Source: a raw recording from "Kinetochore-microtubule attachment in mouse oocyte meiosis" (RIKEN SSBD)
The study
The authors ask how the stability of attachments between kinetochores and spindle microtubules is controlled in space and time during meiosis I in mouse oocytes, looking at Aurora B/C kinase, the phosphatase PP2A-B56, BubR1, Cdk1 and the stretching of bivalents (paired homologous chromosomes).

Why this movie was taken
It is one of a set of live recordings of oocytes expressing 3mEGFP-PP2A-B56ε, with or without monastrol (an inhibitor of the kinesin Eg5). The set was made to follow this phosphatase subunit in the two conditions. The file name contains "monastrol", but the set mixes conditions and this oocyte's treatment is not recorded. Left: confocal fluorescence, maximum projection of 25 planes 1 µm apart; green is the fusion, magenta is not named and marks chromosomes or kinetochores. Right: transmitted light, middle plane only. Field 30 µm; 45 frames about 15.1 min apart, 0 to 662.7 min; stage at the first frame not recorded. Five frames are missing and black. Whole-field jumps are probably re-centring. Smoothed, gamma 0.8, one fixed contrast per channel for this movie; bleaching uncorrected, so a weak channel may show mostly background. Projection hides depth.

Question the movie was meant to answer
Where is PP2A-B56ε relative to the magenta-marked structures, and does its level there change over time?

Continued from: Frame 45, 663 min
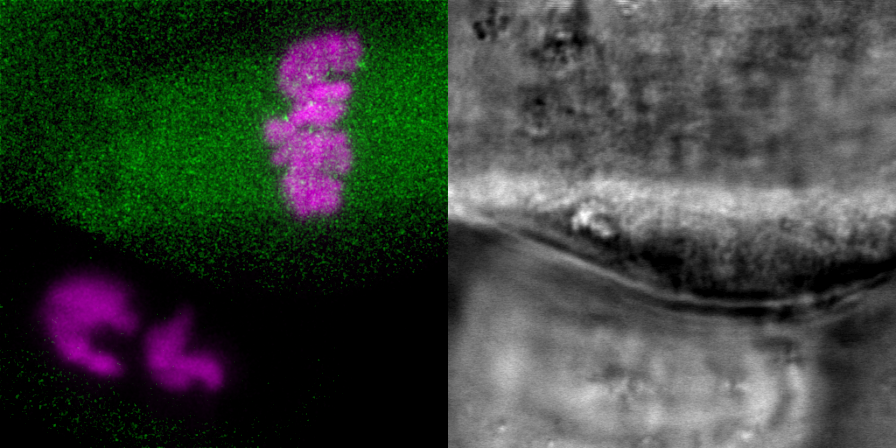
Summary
The oocyte starts in prophase I, with its nuclear envelope keeping most PP2A-B56ε away from the chromatin (0 min). The envelope breaks down between 15 and 30 min, probably driven by Cdk1. Phosphatase foci appear along the condensing bivalents by 45 min, most likely at kinetochores or adjacent centromeres. The bivalents form a ring around a probable microtubule mass, then slender ones line up parallel to a presumed spindle axis (256-286 min), as expected if homologous kinetochores are pulled apart. The foci weaken to about half their brightness over this time.

Congression is still incomplete at 346 min. By 361 min the homologues have separated, presumably through APC/C and separase, and discrete foci are gone. Polar body extrusion follows (377-407 min). The egg keeps its chromosomes condensed, as expected between the meiotic divisions.

Foci return at 437-452 min as the egg enters meiosis II, then become sparse as sister-chromatid pairs gather into a band (482-512 min). After brief loosening at 527 min, a metaphase II-like plate tightens and holds to 663 min, with no sister separation.

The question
The movie answers this largely. PP2A-B56ε has a diffuse pool and discrete foci on or beside the marked chromosomes, without general chromatin enrichment. Its level there changes: foci are absent at 0-30 min, strong and steady from 45 to 166 min, decline from 211 min to about half by 286 min and stay low to 346 min, are missing at 361-377 min, return at 437-452 min, and are sparse but steady from 497 to 663 min. Their return excludes bleaching as the sole cause of the anaphase loss. The decline in meiosis I exceeds that of the diffuse pool, which later recovers, so bleaching does not explain it either.

The decline's cause is open. Another oocyte of the set that also divides loses focal signal in the same way, but a further one gains it until just before division, so the course is not uniform. Recruiters are not imaged: BubR1 is one candidate, but in human mitotic cells B56ε is mainly centromeric, with Sgo2 (PMC6398977). Projection can hide foci, no separate kinetochore marker is identified, and treatment is unrecorded, so monastrol's effect cannot be judged.

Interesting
1. Diffuse PP2A-B56ε occupies probable spindle regions: mainly one side of the bivalents at 286-346 min and both plate faces at 663 min. The phosphatase may associate with the spindle, or exclusion of organelles may simply concentrate soluble protein. The pattern is fairly certain, its cause is not. Compare free mEGFP with labelled tubulin, and depolymerise microtubules.

2. Homologues separate within 15 min of bivalents appearing scattered (346-361 min). Anaphase may tolerate incomplete alignment, as known for a few misaligned bivalents in mouse oocytes (PMC3898714), risking aneuploidy. I am moderately unsure, because a brief plate could fall between frames. Image every 1-2 min with a kinetochore marker and Mad2, then count the egg's chromosomes.

3. The polar body loses nearly all its phosphatase signal between 482 and 663 min, while the egg's diffuse signal stays strong and the polar body's chromatin stays condensed and sharp. The polar body may be degrading the protein, leaking it or deteriorating. The loss is fairly certain, since depth explains at most part of it. Image its whole volume with a viability dye and a stable fluorescent reference protein.

